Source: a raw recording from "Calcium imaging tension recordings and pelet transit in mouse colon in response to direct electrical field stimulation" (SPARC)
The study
Colons were excised from adult mice, flushed and perfused with oxygenated Krebs-Ringer's at 35 degrees. The authors stimulated the colon electrically and recorded tension, pellet transit and calcium in the middle colon, to determine how direct stimulation affects colonic motility.

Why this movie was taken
It is one of a collection of recordings covering nitrergic neurons (nNOS), cholinergic neurons (ChAT) and Kit-positive interstitial cells of Cajal; it was not chosen for what it shows and may be uneventful. Here nitrergic myenteric neurons express the calcium sensor GCaMP6f (grey, brighter when calcium rises). The proximal colon is stimulated at 20 Hz for 10 s while the middle colon is filmed. Single widefield view, gamma 0.8, one contrast throughout. 479 frames, each the mean of 5 raw frames, about 0.3 s apart and about 143 s in all, if 0.060 in the file name means seconds per raw frame. Averaging blurs faster events. The stimulus onset is not given and the scale is uncertain. Movement and bleaching are not corrected, so tissue shift or focus change can alter brightness.

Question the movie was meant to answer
Does calcium in nitrergic neurons of the middle colon change when the proximal colon is stimulated, and if so when and in which cells, and does the tissue move?

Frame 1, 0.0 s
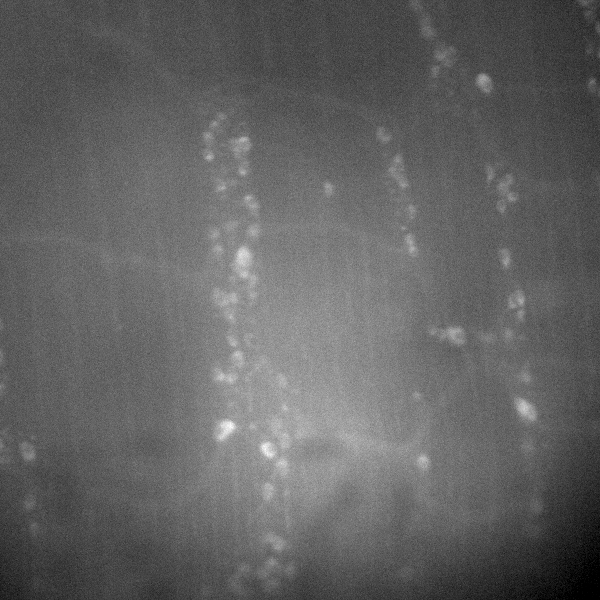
The nitrergic neurons of the middle colon sit in the myenteric plexus, the nerve network between the circular and longitudinal muscle. Their cell bodies line up in elongated ganglia, seen here as several roughly parallel rows with a few solitary neurons between them. Mouse colonic ganglia usually lie along the circular muscle, so the rows probably run around the gut. The faint crossing strands are probably nerve fibre bundles linking ganglia, and the fine streaks parallel to the rows may be axons supplying circular muscle.

In other work, nNOS neurons include inhibitory motor neurons and descending interneurons. Spikes open voltage-gated calcium channels, and calcium–calmodulin activates nNOS; the resulting nitric oxide relaxes muscle, directly and through interstitial cells. GCaMP6f therefore reports a signal that both follows firing and drives transmitter synthesis. Stimulating the proximal colon tests whether excitation travels down to these cells, through nerve pathways or through stretch from a moving contraction.

Most somata are dim but discernible, and a handful are much brighter, one with a darker centre that fits a sensor-poor nucleus. Those cells may be active, have higher resting calcium or simply express more sensor; one frame cannot separate these, so this is only a provisional baseline.

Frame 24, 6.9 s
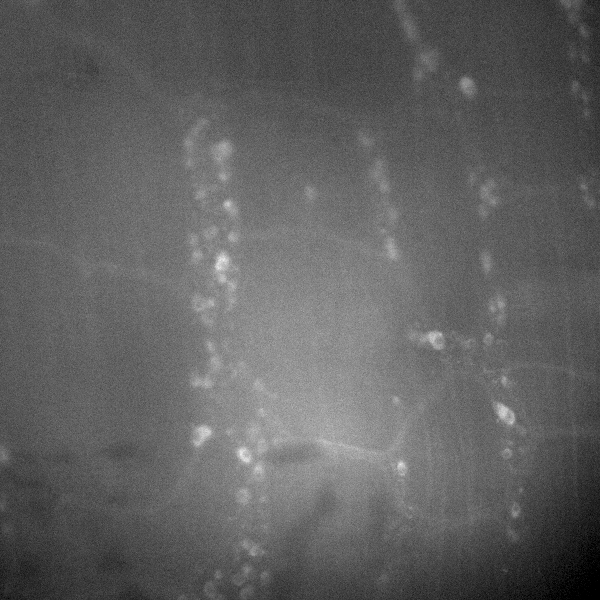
The gut wall is drifting under the lens, and the nitrergic network is carried with it; no network-wide calcium response appears. The ganglia move mainly across their rows from the start, which is along the gut if the rows are circumferential, with only a small slide along them. The rows keep almost the same spacing, so this patch is mostly being carried rather than shortening. Muscle pulling from outside the field could do this, but so could passive drift.

The wall also tilts or shifts in depth, mostly between 2.4 and 3.6 s. Neurons at one end of the field sharpen into rings while those at the opposite end blur, and an angled fibre bundle becomes clear at the same time. Such opposite changes fit focus better than shared firing. Several neurons now show dark centres, supporting the idea of sensor-poor nuclei.

One small soma beside the brightest cell of the largest ganglion brightens from about 3 s, peaks near 5 s and fades by 6.9 s while its neighbours change little. This is probably an isolated spontaneous calcium transient, although its start coincides with the refocusing. Nothing here marks stimulus onset.

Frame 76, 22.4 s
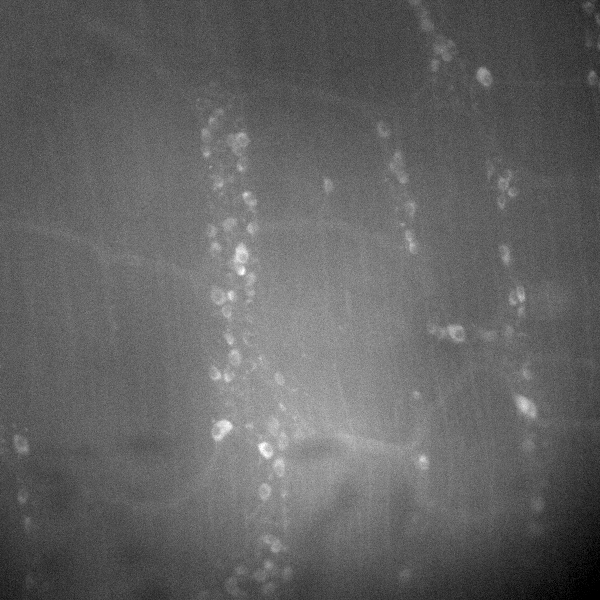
The gut wall makes a quick excursion and swings back, carrying the nitrergic network; steady passive drift now looks less likely than muscle pulling from outside the field. The neurons blur by 9.6 s, and between about 11 and 12.6 s they all jump obliquely, drawn into streaks in the same direction, so the wall moved appreciably within one averaged frame. They then travel back across the rows, fastest before 17.4 s, and go past their position at 6.9 s, bringing another row into view. Spacing between and within ganglia changes by only a few per cent and recovers, arguing against strong local shortening. A spontaneous contraction could do this, as could handling.

Neurons in the largest ganglion sharpen into rings while those at the lower end of the opposite ganglion blur, again fitting tilt. Two small somata in the large ganglion flicker on their own: one brightens repeatedly between about 16 and 22 s, the other near 21 s, each for a second or a few, while the ring-shaped cells touching them stay steady. These are probably spontaneous calcium transients; in other work many nitrergic neurons of the mouse colon fire this way between motor complexes (PMC4639702). No ganglion-wide response is evident.

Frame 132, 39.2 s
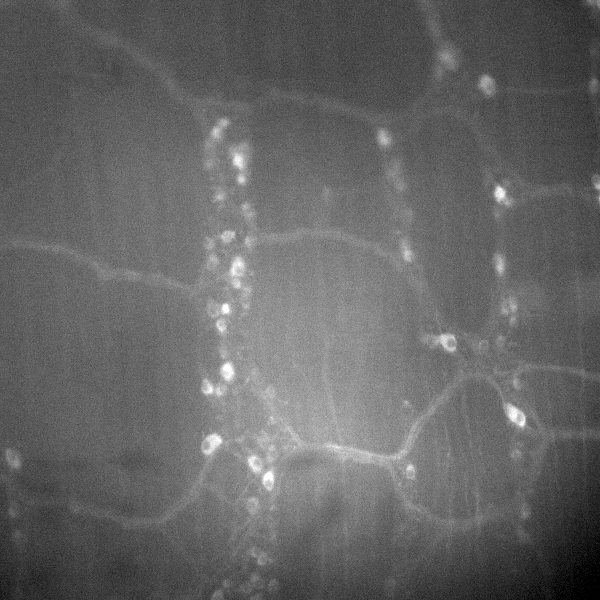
The nitrergic network now shows its first network-wide calcium response, beginning at about 37 s. Fibre bundles linking the ganglia brighten together across the field and reach half of their final rise within about a second in most places; thin strands parallel to the rows, probably axons to circular muscle, join them. The earliest somata rise with the fibres, including one in a small cluster of the opposite row and a small one in the middle of the largest ganglion. Many others follow about 1–2 s later, while close neighbours change little. The wall refocuses too, but bundles brighten even where nearby somata blur, so focus alone cannot explain it.

Proximal stimulation has probably just begun, sending spikes down axons that cross the ganglia; four sister recordings of the same protocol brighten at nearly the same recording time. The selective somata may be recruited synaptically or by spikes invading backward from their own axons. If the motor axons are firing, nitric oxide would be expected to relax muscle here.

Before this, the wall swung along the rows from about 25 to 27 s, back until 30 s, then obliquely until about 33 s, and returned across them without comparable fibre brightening. Those earlier excursions therefore look spontaneous rather than evoked.

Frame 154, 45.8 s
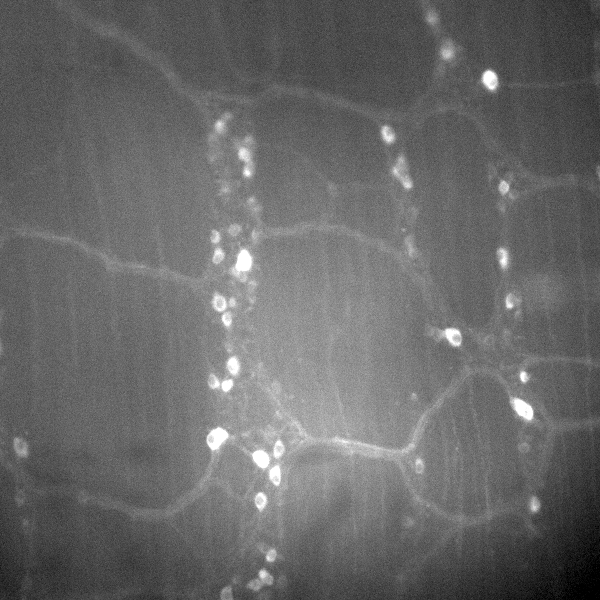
The response is spreading through the cell bodies: nitrergic somata keep gaining calcium while the connecting bundles add a smaller further rise and level off by about 42 s. The clearest step comes between about 41 and 42.5 s, when a large soma in the largest ganglion, one near its lower end and a solitary neuron brighten strongly. A few previously faint cells join by 45.8 s. Several dark-centred cells now look filled while other nuclei remain sharp, so defocus alone is unlikely; nuclear calcium may have risen, but the brightest cells also reach the display's limit.

Recruitment is uneven. The small soma that lit up early in the largest ganglion fades by 44.6 s, while its ring-shaped neighbour keeps rising. Such staggered timing probably reflects different synaptic input, excitability or calcium clearance, and seconds-long rises would fit calcium summing during a 20 Hz train.

The wall has fallen still: apart from brief blurs at 40.4 and 43.7 s it moves at roughly a third of its typical speed over the preceding half-minute, with none of the earlier swings. Sister recordings also become quiet while their neurons respond. Nitrergic relaxation would fit, because removing nitric oxide signalling greatly enhances contractions of mouse proximal colon (PMC6416298), though calcium cannot show relaxation directly.

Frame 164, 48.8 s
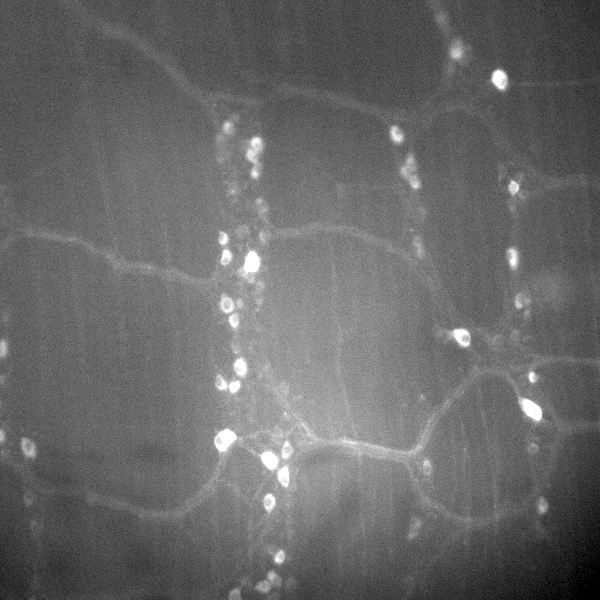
The calcium response has reached a plateau: most responding nitrergic somata hold their signal, while a few neurons still change on their own schedule, and the brightest are at the display's limit, so further change in them would be hidden. A soma near the lower end of the largest ganglion brightens at 47.3 s and then partly eases. One at the opposite end rises sharply between 48.2 and 48.8 s, beside two neighbours that change less, so this late rise is hard to explain by focus alone. It probably reflects delayed synaptic recruitment or local ongoing activity. A small cell in the upper half of the largest ganglion has meanwhile fallen back to its resting brightness, so some neurons stop responding while the fibres are still active.

The fibre bundles remain bright with no new wave. They have now been bright for almost 12 s on the movie's clock, slightly longer than the 10 s train; firing may outlast the train a little, or the assumed frame time may be too long.

The wall glides slowly across the rows, probably along the gut, with ganglion spacing nearly constant. That still fits traction from outside the field or passive drift better than strong local contraction.

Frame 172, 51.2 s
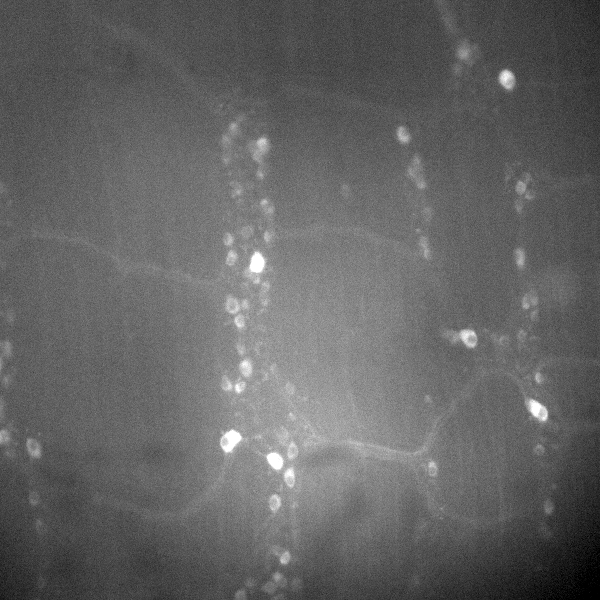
The stimulus-driven firing has probably just stopped: calcium in the nitrergic axons collapses while the cell bodies recover more slowly. The bundles linking the ganglia hold until 49.1 s, then fade together across the field, losing half of their rise by 49.7 s and falling more gently after 50 s; the thin strands parallel to the rows, probably motor axons, largely vanish with them. Faint somata beside these bundles stay resolved and the wall glides only slightly, so defocus is an unlikely main cause.

The fibres were bright for about 12 s on this clock, having switched on near 37 s. That is close to the 10 s train, given that the frame time is itself inferred, and such an abrupt start and stop strengthens the link to proximal stimulation. Thin axons have a high surface-to-volume ratio and usually clear calcium quickly. Larger somata clear it more slowly, which could explain why many dim only partly, some regaining dark nuclei. A few in the largest ganglion and the opposite row stay very bright, at the display's limit, so a decline in them could be hidden; continued firing there remains possible.

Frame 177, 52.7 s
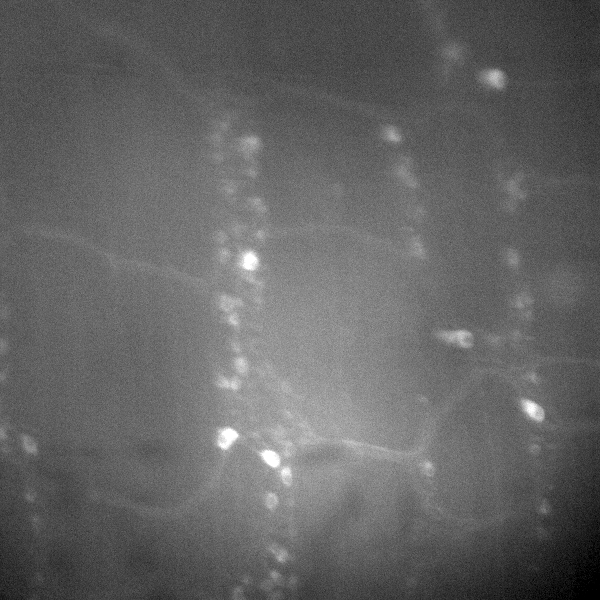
The gut wall has begun to pull quickly along its length, probably because muscle is contracting just after the stimulus. The slow glide seen during the response turns round near 51.3 s; the nitrergic network creeps the opposite way across its rows until 52.4 s, then jumps farther in that direction within the next averaged frame, smearing somata across the rows while bundles running with the motion stay distinct. One end of the ganglia travels about three times as far as the other, with little matching vertical shift expected of rotation, so the wall is probably shearing or tilting as well as being carried.

The pull starts about 3 s after axonal calcium collapsed. Four sister recordings, two of nitrergic and two of cholinergic neurons, also lie still during the train and begin to move fast within seconds of its end. An evoked after-contraction is therefore more likely than a chance spontaneous one. Loss of inhibition could release it, since blocking nitrergic signalling enhances contraction in mouse colon (PMC6416298), but cholinergic excitation could drive it as well.

Calcium itself shows no new event. The bundles do not rebrighten, and the brightest somata hold their signal through 52.4 s; their later dimming and the loss of nuclear rings are mostly motion or focus blur, not faster calcium clearance.

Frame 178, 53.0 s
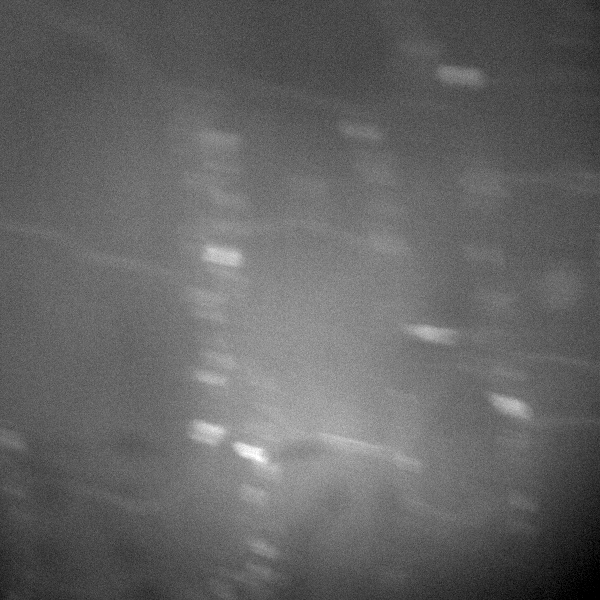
The gut wall is still being pulled fast along its length, in the same direction as in the previous frame, so this is one continuing contraction-driven excursion and not a brief twitch. Each nitrergic soma is smeared to roughly twice its width, about as far as it has been displaced, so the wall moved throughout this averaged frame.

The pull remains uneven around the gut: neurons at the upper end of the field travel about twice as far as those at the lower end, again without the displacement expected of rotation. Row spacing at a given level hardly changes, so this patch is probably sheared or tilted by muscle shortening elsewhere, perhaps the longitudinal layer or a neighbouring segment, more than it is shortening itself.

No calcium change can be read here. All somata dim as their light is spread out, and bundles crossing the motion disappear while one lying along it survives. The strongest responders are still the brightest, so their calcium has probably not collapsed.

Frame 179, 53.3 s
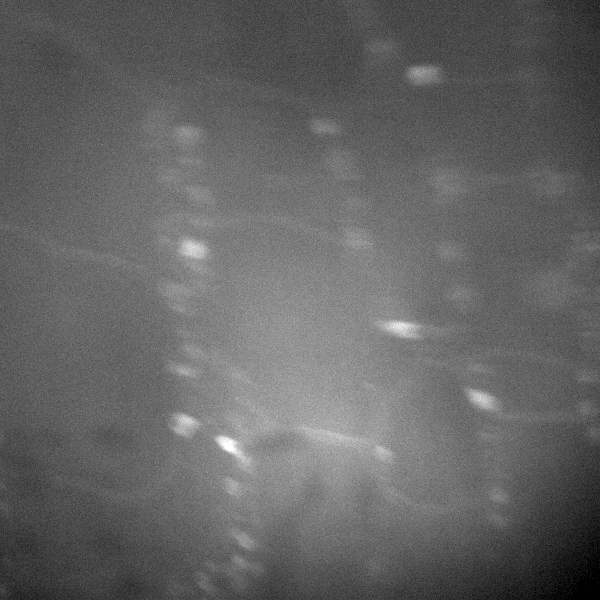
The pull along the gut continues in the same direction but is losing speed, so the muscle driving it is probably nearing the end of its shortening or meeting the tissue's elastic resistance. Nitrergic somata are still displaced by more than a soma width, yet each is much less smeared than at 53.0 s, meaning the wall slowed within this averaged frame. The excursion brings neurons of another ganglion into view at one edge.

The shear persists: neurons at the upper end of the ganglia travel nearly twice as far as those at the lower end, while neighbouring rows move together at any given level. The patch is still mainly being dragged. The largest ganglion shortens along its row by only about 1%, too little to show that circular muscle is contracting here.

Somata look brighter and fine strands reappear because their light is less spread out. The linking bundles do not regain their stimulus-period brightness, so no second nitrergic volley is evident. The strongest responders still stand out, fitting slow somatic calcium recovery, although high sensor expression could contribute.

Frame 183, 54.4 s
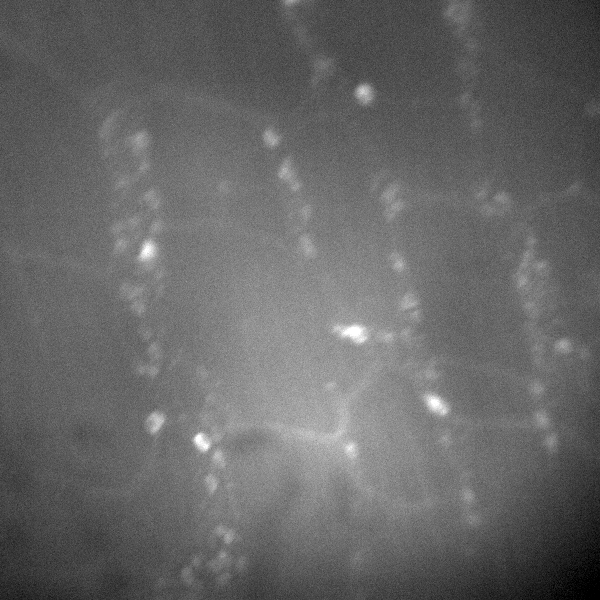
The excursion along the gut is settling into a slower creep, and this patch of wall is now shortening itself. After a large step by 53.6 s, the nitrergic somata keep moving the same way at roughly half that speed, without turning back, so the muscle is probably still shortening or holding tension. Most ganglion rows are 2–5% shorter than before the pull, and they have drawn closer, by about 5–9% at their lower ends but only 1–4% at their upper ends. Local contraction along and around the gut would fit, as would foreshortening of a tilting wall. The upper ends still travel about twice as far as the lower ends, a pattern of shear more than rotation.

Linking bundles and fine strands reappear at 53.6 s as motion blur ends, but do not brighten further, so there is no sign of a second volley. The lower ganglion sharpens, then softens, which fits focus. The strongest responders remain bright over 4 s after axonal calcium fell, some with dark nuclei: slow somatic clearance, continued firing or high sensor expression could explain this.

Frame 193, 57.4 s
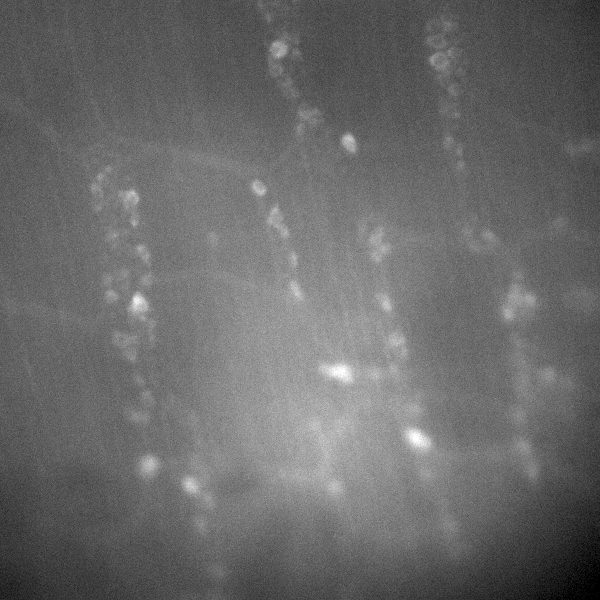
The motion has turned from along the gut to mainly around it, while the patch keeps shortening in both directions, probably as both circular and longitudinal muscle contract. The nitrergic somata make their last clear step across the rows by 55.0 s, then slide steadily along them, fastest at first. Ganglia are also getting shorter: somata at the two ends of the largest one draw another 4–5% closer and the opposite row shortens by about 4%. The rows also draw 2–3% nearer to one another. By 57.4 s most of the patch is about 6–9% shorter along the rows and 3–12% narrower across them than before the pull. This strengthens the case for local contraction after the stimulus, although tilt could foreshorten it. The largest ganglion slides about one and a half times as far as the row at the opposite edge, so the wall is still shearing.

The wall is certainly tilting or bending: upper neurons sharpen into rings while the lower somata and their branching fibre bundle blur together. The fine streaks along the rows that emerge from 55.0 s are probably axons near circular muscle coming into focus rather than firing again, since the linking bundles do not brighten with them. Apparent dimming of the lower responders is similarly unreliable; a few other somata remain bright.

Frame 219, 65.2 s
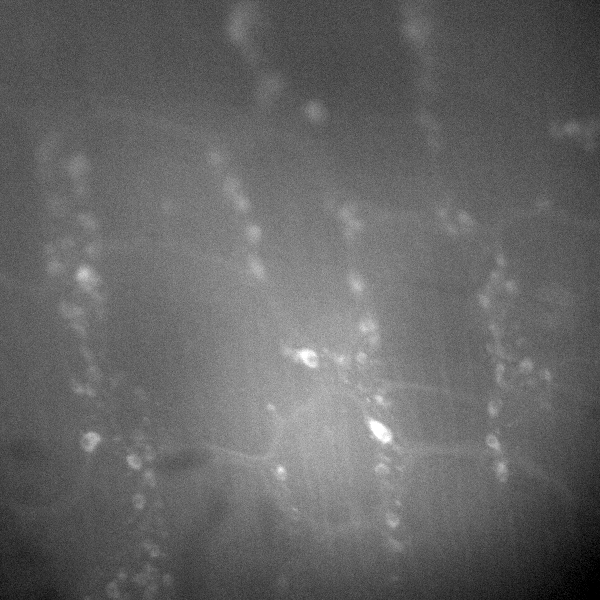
The gut wall is relaxing and being drawn out again, reversing the shortening that followed the stimulus. The ganglia keep sliding along their rows until about 60 s, then turn back, creeping across the rows throughout. From about 61 s the patch expands: by 65.2 s rows lie 8–12% farther apart and are about 3–9% longer than at 57.4 s. Expansion in both directions fits muscle relaxing under renewed stretch better than simple carriage. Nitric oxide could contribute, but so could passive recoil, a neighbouring contraction or tilt.

The wall's tilt also reverses: the lower neurons and branching bundle, blurred at 58.6 s, sharpen as the upper ganglia blur. Small puncta near the solitary bright neuron, probably axonal varicosities, appear with this focus, so they do not show renewed firing.

Many refocused somata have dark nuclei, including the solitary neuron, fitting calcium recovery. One soma remains exceptionally bright about 15 s after axonal calcium fell, making high sensor expression or continuing activity likelier than slow clearance alone.

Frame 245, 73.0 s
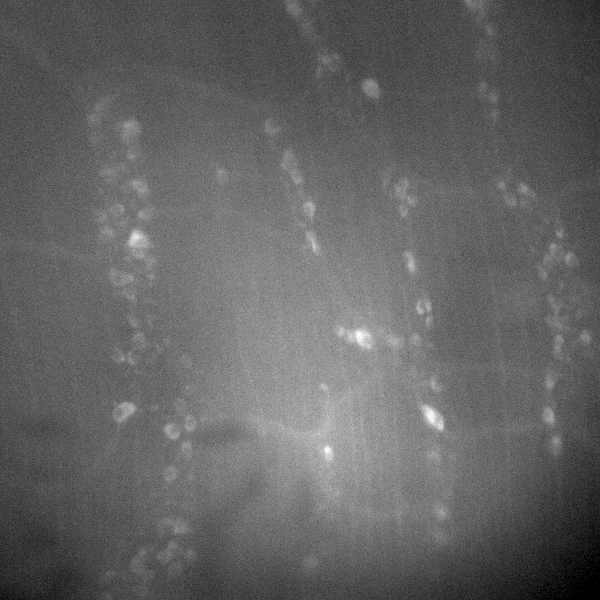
The pull along the gut finally reverses while the nitrergic neurons stay in post-stimulus recovery; no second calcium response appears. The wall keeps going in the original direction until about 67 s, then steps back quickly until about 69–70 s, before the step slows and the main motion turns along the rows. This recoil comes about 14 s after the pull began, so muscle has probably let go here or a neighbouring segment now pulls the other way. Lower parts of the rows separate by a further 8–9% until about 70 s, then ease back slightly, while the largest ganglion ends only 1–2% longer. Lengthwise relaxation fits better than local circular contraction. After 70 s the largest ganglion slides up to about twice as far as the opposite row, so shear persists.

Tilt reverses again: upper somata sharpen into rings while lower cells and bundles soften, making their dimming unreliable. Many refocused somata show dark nuclei, fitting low calcium. The exceptionally bright soma shows no clear net decline, gaining visible texture, and remains the brightest some 22 s after the axons fell. Because it was already among the brightest in the first frame, this strengthens the case for high sensor expression, with ongoing activity still possible.

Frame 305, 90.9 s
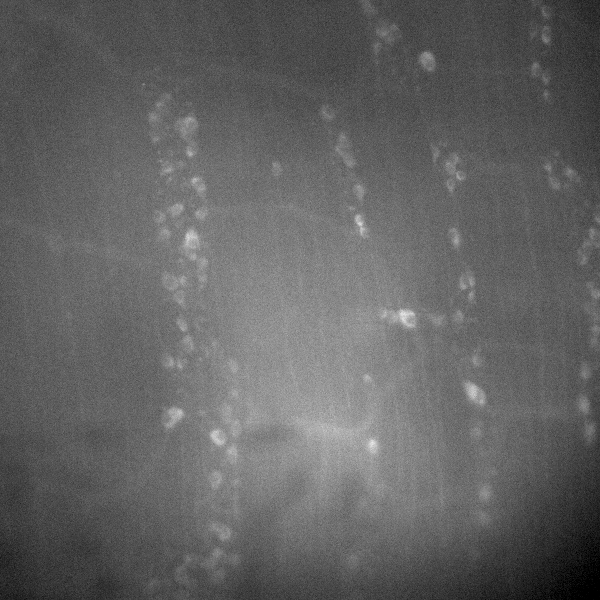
The nitrergic network has no second volley, but single cells are firing again while muscle still tugs the wall. A soma near the upper end of the largest ganglion brightens strongly at 78.4 s, and again near 84.4 s, for a few seconds each time, while its neighbours stay steady. A cell at the lower end of the middle row does so near 88 s. These are probably spontaneous calcium transients, or local input, since no linking bundle brightens with them.

All rows creep across their own axis, probably along the gut, until about 82 s, then slow. Superimposed on this creep, every row jerks together along its axis between 79 and 82 s and returns by 85 s, resembling the pre-stimulus swings and therefore probably reflecting contraction outside the field. A slower slide the same way follows from 85 s. Rows finish about 4–7% closer at their upper ends but only 1–3% closer at their lower ends, while the largest ganglion is 2–3% longer; this modestly reverses the earlier lengthwise stretch, although tilt could contribute.

Focus sharpens the lower cells and puncta at 76.0 s, then blurs them by 79 s, and a linking bundle later re-emerges with local focus, which is weak evidence for firing. The small solitary responder shows a darker centre at 76.0 s, fitting calcium recovery. The exceptionally bright soma looks dimmer by 90.9 s, but its blur prevents deciding whether calcium fell.

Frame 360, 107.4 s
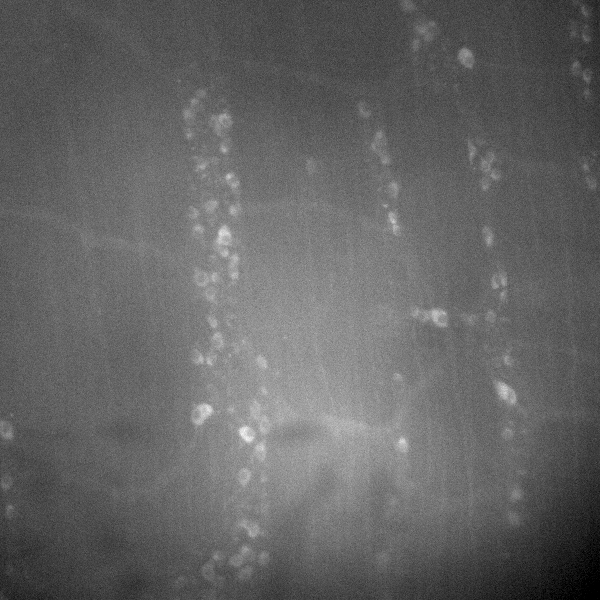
The nitrergic neurons show scattered single-cell transients while muscle repeatedly pulls the wall; no second volley appears. A soma in the cluster of the row opposite the largest ganglion brightens for about 5 s from 94–95 s, and its lower neighbour brightens at 102–103 s. A cell at the lower end of the middle row peaks near 104.4 s. In the largest ganglion one small soma near the middle brightens at about 95 and 104.4 s, and another higher up at 101.4 s. These cells brighten at different times with close neighbours steady and without the linking bundles, so they are probably genuine local or spontaneous activity.

Every row creeps steadily across its axis, probably along the gut, bringing another row into view. On top of this, the rows slide together along their axes by 93.6 s. By 96.3 s, those away from the largest ganglion have gone at least two to three times farther than it has, without the displacement expected of rotation. This shear implies uneven pull around the gut at successive levels, perhaps from circular muscle contracting more strongly in a neighbouring band. It springs back by 99.3 s; a smaller, more uniform slide follows and reverses by 107.4 s. Such recurrence, nearly half a minute or more after the response ended, fits spontaneous contractions better than a direct stimulus effect. Lower somata sharpen into rims around dark nuclei as a linking bundle above softens, again fitting tilt.

